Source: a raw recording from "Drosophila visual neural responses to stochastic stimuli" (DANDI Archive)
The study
The authors alter ion channel expression in single cell types of the fly's motion-detection circuit and ask how the timing of excitatory and inhibitory inputs to the direction-selective T4 and T5 cells relates to their speed tuning. Mi1 is an excitatory medulla input to T4 (light edges).

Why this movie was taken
It is one of many recordings, collected to measure the responses of circuit neurons to visual stimuli in control and manipulated flies; it was not chosen for what it shows and may be uneventful. A living female fly overexpresses the potassium channel slowpoke in Mi1. Two-photon imaging (930 nm) of Mi1 in the optic lobe; one panel, GCaMP6f fluorescence, brighter as calcium rises. What was shown to the fly during this clip is not stored. The clip is an excerpt (raw frames 10499-11278 of 11576), 4 raw frames averaged per frame, 195 frames about 0.31 s apart, 0 to 59.69 s, assuming 13 Hz (the series header says 3 Hz, taken to be an error). Smoothed by 1 px, fixed contrast; scale not recorded, orientation uncertain. Frames appear already motion-corrected, so black margins and jumps can occur; 4 raw frames were moved back. Horizontal stripes or uniform flicker are probably stray stimulus light. Bleaching is not corrected.

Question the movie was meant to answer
Does Mi1 fluorescence change over this minute, and if so where, when, and together or separately across the field?

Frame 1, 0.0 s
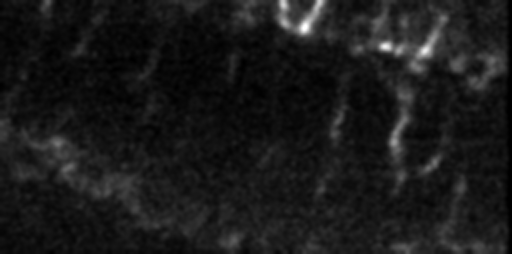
Mi1 neurons repeat once per column through the fly's medulla, each sending one process down through the layers and branching in M1, M5 and M9/10. From other work, light onset silences L1, which relieves its glutamatergic inhibition of Mi1. Mi1 then depolarises and, through acetylcholine, excites T4 dendrites in M10, so the timing of its calcium rise and fall helps set T4's speed tuning. Here Mi1 carries extra slowpoke, a potassium channel opened by depolarisation and calcium, which would be expected to speed repolarisation and perhaps shorten or shrink responses.

In this frame, GCaMP6f picks out thin, roughly parallel Mi1 neurites crossing a dark zone between two arbor layers: a patchy layer with bright knots and loops, and a fainter, diffuse band on the opposite side. These are probably two of the three arbor levels, but with orientation uncertain I cannot say which.

The cells do not look alike. A few arbors and one crossing neurite are bright, while neighbouring columns are barely visible. That could mean higher calcium, stronger GCaMP expression, or simply more of the cell lying in the focal plane. One frame cannot separate these, so it serves as the baseline: changes within each column will be the informative part.

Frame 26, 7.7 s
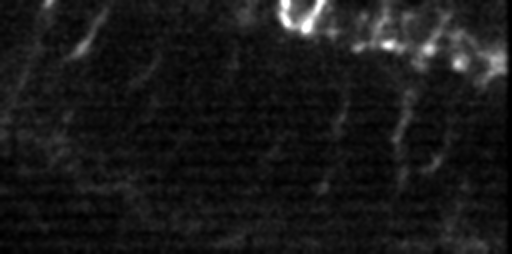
Mi1's diffuse arbor band drops to about a third of its signal between 4.3 and 4.9 s, in many columns at once, probably because the fly's visual stimulus changes. Stray display light supports this: until 4.0 s it jumps from frame to frame, then at 4.3 s fine stripes appear and its scatter halves, while its mean falls only slightly. A display that stops flickering would remove the light increments that drive Mi1. In other work Mi1 has a fast ON response, and its calcium returns to baseline when light ends (PMC13211874). The pace suits calcium clearance reported by GCaMP6f, and the thicker crossing neurites dim too.

The patchy layer does not follow. Its knots persist, and its looped arbor, low at 1.2 s, is almost four times brighter by 7.7 s, together with two neurites at the far end of the field. Either the two arbors respond differently, or an oblique plane cuts different cells in each layer. A small focal drift may add to this, but would not explain why the fall coincides with the display change. Slowpoke's effect cannot be judged without a control.

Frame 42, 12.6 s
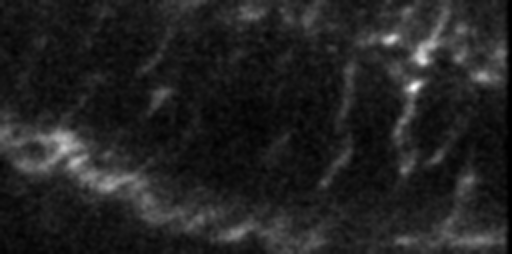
Mi1's diffuse arbor band returns across many columns as the display seems to resume flickering, so a shared, light-driven calcium rise is the best reading. The stripes fade at 9.2 s and stray light begins to jump from frame to frame again. The band starts to rise at 9.5 s, is about three to four times brighter by 10.2 s and reaches five times by 11.1 s. Repeated light increments would release Mi1 from L1's inhibition again and again, and GCaMP6f would sum the responses. The band's earlier fall began with the stripes, so both of its changes are tied to the display.

The looped arbor in the opposite layer does the reverse, falling from its peak at 8.3 s to about a quarter by 12.6 s, and the two far neurites dim as well. The patchy layer may prefer steady light, or may belong to cells viewing another part of the scene. The tissue shifts slightly within the plane at 12.6 s, so the change of outlines in that frame, including the ring in the band, is probably movement. It came well after the rise and does not explain it.

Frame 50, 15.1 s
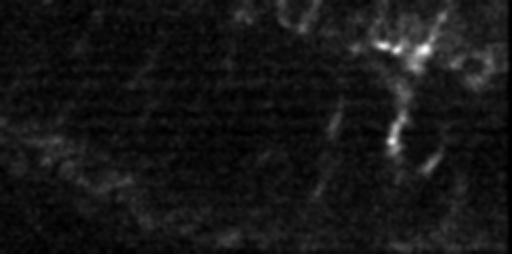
Mi1's diffuse arbor band loses over half of its GCaMP6f signal between 14.2 and 14.8 s, across many columns, just as stripes replace the frame-to-frame jumps in stray light. This is the second such fall, about 10 s after the first, so calcium is probably dropping because a flickering display gives way to a steadier one. The same bends in the band are still faintly visible at 14.8 s, which fits cells dimming in place, and a fall within about 0.6 s is compatible with GCaMP6f decay.

The thick neurite divides along its length: the stretch beside the patchy layer brightens while its bandward end fades with the band, and the patchy layer's knots stay bright. Calcium may therefore fall unequally between compartments, or the oblique plane may cut more than one cell along this path.

The looped arbor stays dim. Its slight reappearance at 12.9 s came as the tissue slid back from a brief in-plane shift, and it was fading again by 13.5 s.

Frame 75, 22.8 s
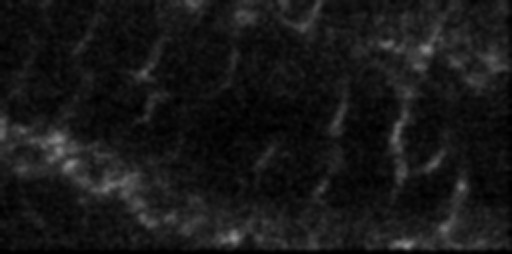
Mi1's two arbor layers again change in opposite directions as the display changes. While stripes mark what is probably a steady display, the diffuse band stays at its floor and the patchy layer climbs, its knots, ring, looped arbor and the thick neurite almost doubling together from 15.1 to 19.1 s. The stripes end at 19.4 s, the band returns by 20.0 s and the patchy layer falls to less than half by 20.3 s. This repeats the change near 10 s, so a visual response is far more likely than a drifting focal plane.

Within the flickering period the cells seem to follow single changes of light. Stray light is weakest at 20.3 s and strong at 21.2 s; the thick neurite is dim at 20.3–20.6 s and brightest at 21.5 s, with both arbor layers. A delay of roughly 0.3 s suits an ON cell reported by GCaMP6f.

The patchy layer is faintest at 22.2 s, with the band still clear. Both arbors belong to Mi1, so either the layers respond differently to steady light, or an oblique plane samples different columns in each.

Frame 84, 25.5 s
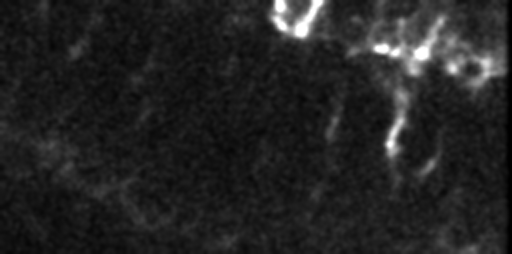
Mi1 follows a dark and then a bright moment in the display, giving the clearest shared calcium change so far. Stray light is very low at 23.7 s, and at 24.0 s both arbor layers and the crossing neurites dim together with outlines kept. It then rises at 24.3 s and by 24.6 s settles at about twice its usual level, and by 24.6 s both layers are bright. Over the flickering periods so far the thick neurite has followed stray light with a lag of about 0.3 s, as expected of an ON cell.

The layers then part. The diffuse band answers the brighter display only briefly, peaking at 24.6 s and falling to under a third by 25.5 s although the light stays on. The patchy layer's knots, ring and looped arbor keep rising, to about five times their 24.3 s level, and the thick neurite brightens except at its bandward end. A transient response in one layer and a sustained one in the other could reflect compartment-specific calcium, or different columns cut by an oblique plane. Slowpoke might shorten the band's response, but a brief response is not proof of that.

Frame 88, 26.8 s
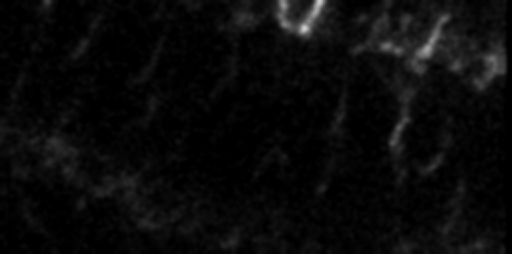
Mi1's sustained calcium signal in the patchy layer collapses when the display light goes off. Stray light vanishes between 26.2 and 26.5 s, and the knots, ring, looped arbor and thick neurite start to fall in the same frame. By 26.8 s the patchy layer is down to about a third, with its outlines kept. Removing the small stray-light offset does not account for this loss, so the natural reading is light offset: L1 depolarises, inhibits Mi1 again, and calcium clears at a pace GCaMP6f can report. Slowpoke could hasten that repolarisation, but only a comparison with control cells could show it.

The diffuse band does not change at light offset. It had already fallen to its floor while the light was still on, and it stays there once the background is taken into account. The thin crossing neurites stand out better mainly because the haze of stray light has gone.

One layer therefore followed the light to its end, while the other had responded only to its onset.

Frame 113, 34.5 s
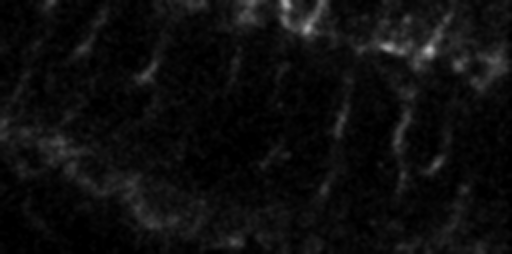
Mi1's two arbor layers now rise and fall largely together, in what looks like a slow, shared calcium signal with almost no display light. The patchy layer keeps falling to 28.0 s, when the looped arbor is almost lost and the band and crossing neurites are also faint. Both layers then recover, far more weakly than during the light.

The rise passes in order. The band leads from 29.2 s and peaks near 30.8 s; the patchy layer's knots, ring and the thick neurite peak at 31.7–32.3 s; the looped arbor follows at 32.6 s. The band is back to its floor by 33.2 s and the patchy layer is low by 33.8 s, with a partial return by 34.5 s. Mi1 columns map visual space, so something dim crossing the view could activate them in turn, but stray light gives no sign of a stimulus, and spontaneous or arousal-linked activity remains possible.

Outlines stay recognisable throughout, so focus need not be invoked for the main change. Slowpoke's contribution remains unresolved.

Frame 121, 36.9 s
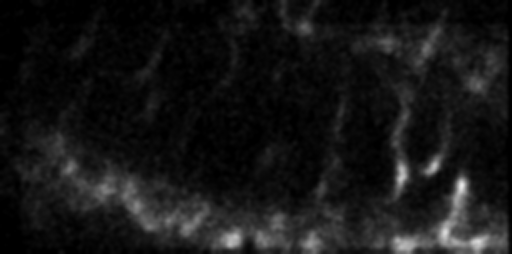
Mi1 calcium is steady for most of this interval, then rises steeply at one end of the band. From 34.5 to 36.0 s the knots, looped arbor, crossing neurites and band change little. At 36.3 s the foot of the edge neurite, the last one beyond the curved neurite, begins to brighten. By 36.9 s this neurite and foot are seven to eight times brighter, the band as a whole has about doubled, and the bandward ends of the thick and curved neurites have joined in. A start confined to one group of columns, with the rest of the band following, is what a local visual stimulus entering the view could produce, since Mi1 columns map visual space. Stray light barely rises, so any such light must be dim or small; spontaneous activity or fly movement is also possible.

Part of this frame is missing. It contains raw images that were moved back after misalignment, which blanked the margins next to the looped arbor and the far neurites, so their dimming cannot be read. It also blurs the tissue, and brain movement may contribute. The brightening lies away from the blanked margins, in structures already faintly visible.

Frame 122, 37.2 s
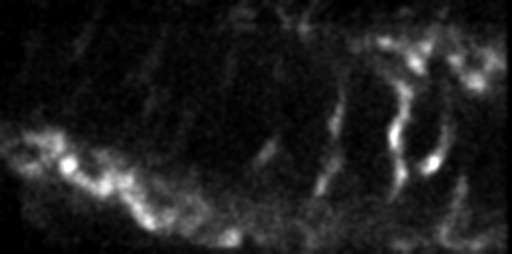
Mi1 activity spreads along the band and up the near columns within 0.3 s. The foot of the edge neurite falls to about half, while the thick and curved neurites rise several-fold along their length and the rest of the band roughly doubles. Its far part resolves into an open loop, a compact knot and a beaded chain, probably because calcium now fills arbors that were too dim to see. The patchy layer's ring and knots brighten too, though the frame is still partly blanked along the margins, and the looped arbor stays lost there for that reason.

The fall at the foot as its neighbours rise fits activity moving from column to column better than one shared depolarisation, and GCaMP6f can follow a change this fast. Something crossing the fly's view could do this. The blurred, realigned image leaves room for some brain movement, which might also shift which structures are sharp, so the changing outlines in this one frame are weaker evidence than the order of brightening.

The beads could be varicosities or loop branches cut across; their form alone does not decide.

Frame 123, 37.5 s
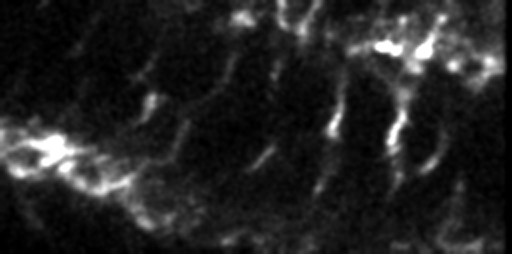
Mi1 activity moves on into the far end of the band and up into the patchy layer. The far loop gains a saturated cluster, about eight times its quiet level, and the next part of the chain is a smooth, curved rim. The patchy layer's knots and ring peak at three to four times theirs, about 0.6 s after the edge neurite. Behind the front, the foot, the curved neurite and the bandward end of the thick neurite fall, as calcium clears from columns that responded first.

A thin, stepped neurite now appears almost from the patchy layer to the rim, probably one Mi1 process and its branch filling with calcium, since dim processes become traceable when they brighten. The image is no longer blanked, and the layers match their usual outlines, which argues against a large change of depth.

An ordered passage from one end of the tissue to the other could be produced by an edge or bar crossing the view. The stimulus is not recorded, and stray light stays far below its level in the bright period near 25 s, so a field filled with equally bright light is unlikely.

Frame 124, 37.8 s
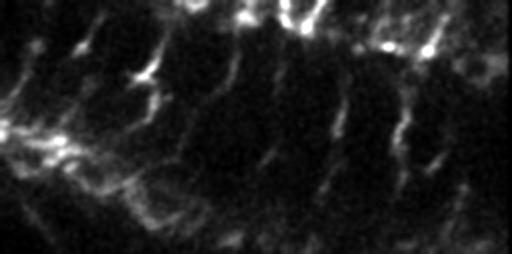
Mi1 activity now reaches the columns farthest from the edge neurite, completing an ordered passage across the tissue. The upper part of the branched neurite is more than ten times its quiet level, with a sharp branch point and a thin lower end bending toward the band, and two more far neurites are appearing beyond it. The looped arbor is at its peak. The regions that led are fading: the ring is down by more than half, and the far band cluster dims and separates into distinct spots and strands.

Since 36.6 s the peak has travelled from the edge neurite's foot, through the band and near neurites, to the patchy layer and then the far neurites, over roughly a second. Such an order suits a moving edge or bar seen by retinotopic Mi1 columns. Along one path the band peaks before the patchy layer by about 0.6 s or more, too long for spread within a single cell, so an oblique plane probably cuts columns viewing different places in the two layers.

Outlines match those seen before the event, so newly visible stretches are probably dim processes filled with calcium rather than a new depth.

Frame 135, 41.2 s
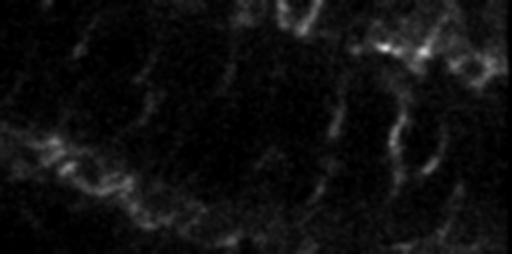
Mi1 calcium falls across the tissue after the wave of activity, fast at first and then slowly. The two neurites at the far end are the last to peak, at 38.2 s, when the rest is already declining. Between 37.8 and 38.5 s the patchy layer loses about half of its signal and the branched neurite and far band cluster also drop, all with recognisable outlines, including the branch point. Calcium clearance and GCaMP6f decay explain this well, because the structures dim in place.

The band then holds a raised level, about twice that before the event, and slips down only slowly to 41.2 s. Lasting residual calcium, or continued weak excitation, could keep it there.

The ring and thick neurite rise modestly from 38.2 s, the ring reaching a small peak by 40.6 s as the far neurites fade, so columns are again out of step; local activity or slight drift could do this. The softening at 39.1 s reverses by 39.4 s, so it is probably brief motion. Whether slowpoke hastened the fall cannot be judged without controls.

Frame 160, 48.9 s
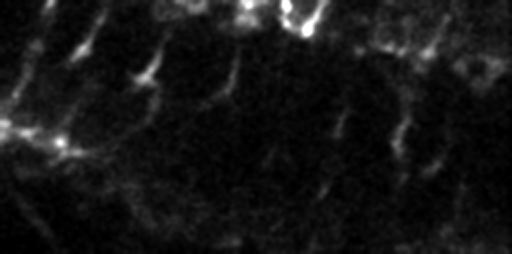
Mi1's layers drift apart for several seconds, then activity restarts at the far columns. From 43.1 to 47.4 s the band fades to its floor, while the patchy layer first brightens, with the looped arbor about doubling to a peak near 45.8 s, and then falls back by 47.4 s. This is slow and happens without stray light, so excitatory drive may be shifting between groups of cells; slow drift cannot be excluded.

At 48.6 s the two far neurites rise alone, about four to five times above their quiet level. By 48.9 s the branched neurite is about seven times brighter, the looped arbor has more than doubled and the nearest stretch of band lights up in beads. The ring and curved neurite remain dim. The active structures keep their shape, including the branch point seen at 37.8 s, so this looks like a local calcium rise rather than a new depth.

These far columns were the last to respond near 38 s and are now the first. Mi1 columns map visual space, so a stimulus entering from the opposite side could do this, though it is not recorded.

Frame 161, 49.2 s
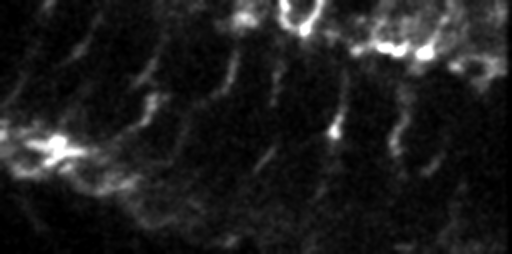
Mi1 activity advances from the far columns toward the middle of the field, in the opposite order to the passage near 37 s. Within 0.3 s the far neurites fall back to baseline and the branched neurite dims at its branch point, while its next stretch toward the band brightens. The far band cluster becomes a saturated star with loops beneath it, nearly seven times its quiet level, and mid-field neurites brighten, one with a bright knot. The patchy layer's knots reach almost four times theirs, and the looped arbor is at its peak. The columns nearest the edge neurite have barely started.

This stepwise order fits retinotopic Mi1 columns excited in turn, as by an edge or bar moving the other way across the view. The abrupt loss in the far neurites suits brief activity followed by calcium clearance in thin processes, which GCaMP6f can largely report within a frame.

Most outlines match those of the quiet tissue, which argues against the focal plane jumping. The lag of the band behind the patchy layer, the reverse of 37 s, supports an oblique plane that cuts differently placed columns in the two layers.

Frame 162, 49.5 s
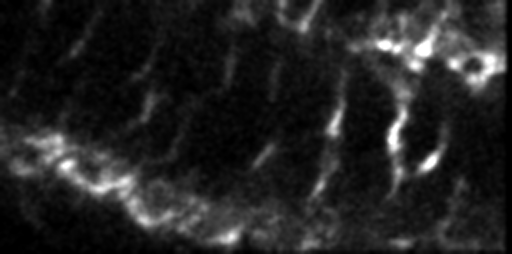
Mi1 activity arrives at the columns nearest the ring. The thick neurite, its curved neighbour and the neurite next toward mid-field brighten several-fold within 0.3 s, along unchanged outlines, to about five times their quiet level, and the ring to about four. The middle of the band peaks with them and resolves into a chain of scalloped rims, perhaps neighbouring columns' arbors cut side by side. Behind the front, the looped arbor falls to less than half and the star-shaped far cluster has broken up into separate loops.

The rise is thus a local calcium increase that has passed from the far columns to the near ones in just under a second. Because adjoining columns sample adjoining parts of visual space, a moving edge or bar would excite them in this order. A tilting focal plane would change outlines and would not make structures brighter than at any earlier quiet moment while leaving their shape alone.

What the fly saw is not stored, and no strong stray light accompanies the event, so the cause stays probable. Slowpoke's effect cannot be isolated here.

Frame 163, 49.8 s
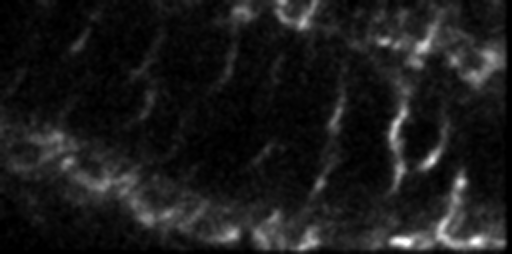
Mi1 activity reaches the last columns of the field: the edge neurite and its foot brighten about threefold in one frame, to seven times their quiet level, and join a bright strip of band. A tuft appears mid-band. Everything that led is now dimming. The ring, thick neurite and far band rims fall by roughly half along largely unchanged outlines, a pace GCaMP6f decay allows, and the looped arbor stays low.

This completes an ordered passage from the far neurites at 48.6 s to this foot at 49.8 s. The foot was the first structure to respond at 36.6–36.9 s, so the direction is reversed. Retinotopic Mi1 columns would respond in this way to an edge or bar crossing the view in opposite directions, and a single focal tilt would not readily produce a passage that keeps each arbor's shape.

The tissue does slip slightly within the imaging plane in this frame, and the ring's rim looks broken, so a little movement is present. It could accompany a behavioural reaction, but it comes after most of the wave has passed.

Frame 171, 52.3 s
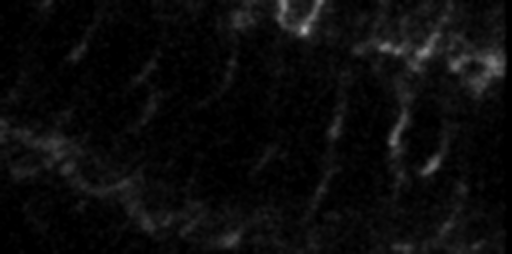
Mi1 calcium clears after the second passage of activity, in the order the columns were excited. The thick and curved neurites drop by roughly half between 49.8 and 50.2 s and then change slowly, keeping their outlines. The edge neurite and its foot, the last to respond, are still clear at 50.2 s and faint by 50.8 s. GCaMP6f decay allows this pace. The band falls more slowly and reaches its floor by 52.0 s.

The patchy layer does not simply follow. Its looped arbor and knots rise slightly to 51.4 s before dimming by 52.3 s, when the band is almost gone. A second, weaker excitation of these columns could do this, since the layers also parted when display light was steady; a slight drift might add to it.

A fast fall followed by a slower tail, with recognisable outlines, also followed the passage near 37 s. The tail may be residual calcium or continuing weak drive. Slowpoke's role in the fast phase cannot be judged without control cells given the same stimulus.

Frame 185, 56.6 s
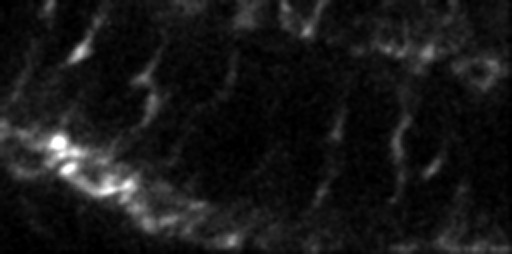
Mi1's far columns begin a third bout of activity after a quiet stretch in which the band sits at its floor and the patchy layer only wavers, dipping at 54.8 s and partly recovering at 55.4 s. At 56.0 s a bright knot appears where a far neurite meets the band at the edge of the field, and that neurite is six times its quiet level at 56.3 s. By 56.6 s the neighbouring far band is five to seven times brighter and its neurites, including the branched one, gain signal, while the edge knot has already faded. The thick neurite, ring and knots have not changed.

The curved rim and saturated knots lie on structures faintly visible before, and outlines elsewhere stay the same, so this is very probably a local calcium rise moving inward from the far edge, not a change of depth. Light entering one side of the view could depolarise such a group of retinotopic columns in turn.

Here the far band and the far neurites beside it rise together, whereas at 48.9 s the neurites led the band. A stimulus moving along a different direction could change that order.

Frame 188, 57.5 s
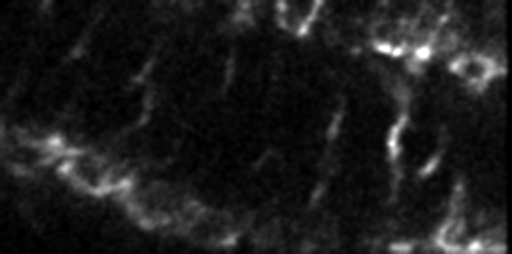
Mi1 activity travels along the layers from the far columns to those near the ring within about a second, a third ordered passage. The far band peaks at 56.6 s, the middle of the band at 56.9 s, the looped arbor, a mid-field neurite and the lower thick neurite at 57.2 s, and the ring, knots, thick neurite and edge foot at 57.5 s. Each rises about three- to sevenfold along its usual outline and then falls, so columns are excited in turn while calcium clears behind them.

This time the band and the patchy layer peak almost together at each place, unlike the passages near 37 and 49 s, when one layer led the other. An edge or bar moving in a different direction would do this if the oblique plane cuts differently placed columns in the two layers. The foot starts slightly before the nearby ring, a small offset within an otherwise simple sequence.

The far band holds about two-thirds of its peak after its first drop, a slower tail like those seen before. Stray light remains low, so the stimulus itself, if there was one, is inferred from the order alone.

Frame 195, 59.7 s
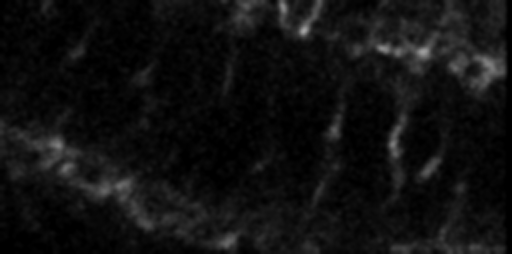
Mi1's columns near the ring lose about half of their signal in one frame as the third passage of activity ends, and a slower decline follows. Between 57.5 and 57.8 s the patchy layer's knots, the ring, the thick neurite and the edge foot drop along unchanged outlines, at a pace calcium clearance and GCaMP6f decay allow. The far band, excited almost a second earlier, is already on its slow tail and barely changes.

From 57.8 to 59.7 s the band and the edge foot fade by about 40%, and the branched neurite fades too, while the knots and looped arbor hold and the ring is near its 57.8 s level at the end after dipping. The band still lies at about twice its level before the event, so residual calcium or weak continuing drive outlasts the peak, as it did after 37 and 49 s.

Three brief responses that each cross the columns in order, followed by a tail, suit retinotopic responses to moving stimuli. Without the stimulus record this remains an inference, and slowpoke's effect on the peak or the tail cannot be read from one fly.

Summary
Mi1 neurons carry light-increment signals down each medulla column to T4. From other work, L1's glutamate and additional GABAergic inhibition shape the ON response (PMC6845231); added slowpoke should hasten repolarisation. Here GCaMP6f showed crossing neurites between two Mi1 arbor layers of uncertain identity.

For 26 s the diffuse band alternated with the display: high for about 5 s while stray light fluctuated (0–4, 10–14, 20–24 s), and three to four times lower for 5 s while it was steady and striped (5–9, 15–19 s). The patchy layer often did the reverse. A brighter display from 24.3 s gave a brief band response and a sustained patchy one, which fell to about a third within 0.6 s of the light going off at 26.2–26.5 s. With almost no stray light, a weak rise came at 29–33 s. Then three waves of activity, at 36.3–38.2, 48.6–49.8 and 56.0–57.5 s, crossed the columns in order, each followed by a slower decline.

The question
Yes. Mi1 fluorescence changes in both layers and in the crossing neurites, and most of this is probably calcium. Changes are shared across columns in the first 26 s and tied to the display: in a control fly and a second slowpoke fly of the same dataset the band was also stronger in every fluctuating 5 s period measured than in the striped ones. The thick neurite followed stray light with a lag of about 0.3 s (r = 0.6), as an ON cell should.

Columns change separately in the three waves. The first runs from the edge neurite's foot to the far neurites, the second in the reverse order, and the third along the layers from far to near. Structures reach about three to twelve times their quiet level with outlines largely kept, so focal shifts are not the main cause. Exceptions are 36.9–37.2 s, when realigned raw images left blank margins and blur, and small in-plane slips such as 12.6 and 49.8 s. A moving edge or bar is the likely cause of the waves, but the stimulus is not stored. Slowpoke's effect cannot be judged from this fly alone.

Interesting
1. Three waves crossed the columns within one to two seconds, two of them in opposite order. Mi1 columns may be tracing moving edges or bars. Moderate confidence: the order is clear, but no stray light confirms a stimulus, and spontaneous or arousal-linked activity remains possible. Test by aligning the waves with the stimulus log, mapping each column's receptive field, and repeating in darkness with leg tracking.

2. The two layers diverged repeatedly, and in the waves the lag between them changed sign with direction: the patchy layer lagged the band by about 0.6 s near 37 s, led it near 49 s and matched it near 57 s. A lag that reverses cannot be conduction within a cell, so an oblique plane probably samples different columns in each layer. Moderate confidence. Test by imaging all arbors of single labelled Mi1 cells.

3. When the display brightened at 24.3 s the band responded briefly and the patchy layer throughout. This may be compartment-specific calcium, perhaps from local input or unevenly placed channels, including slowpoke. Low confidence, because different columns may be involved. Test with full-field steps in single cells, in control and slowpoke flies.

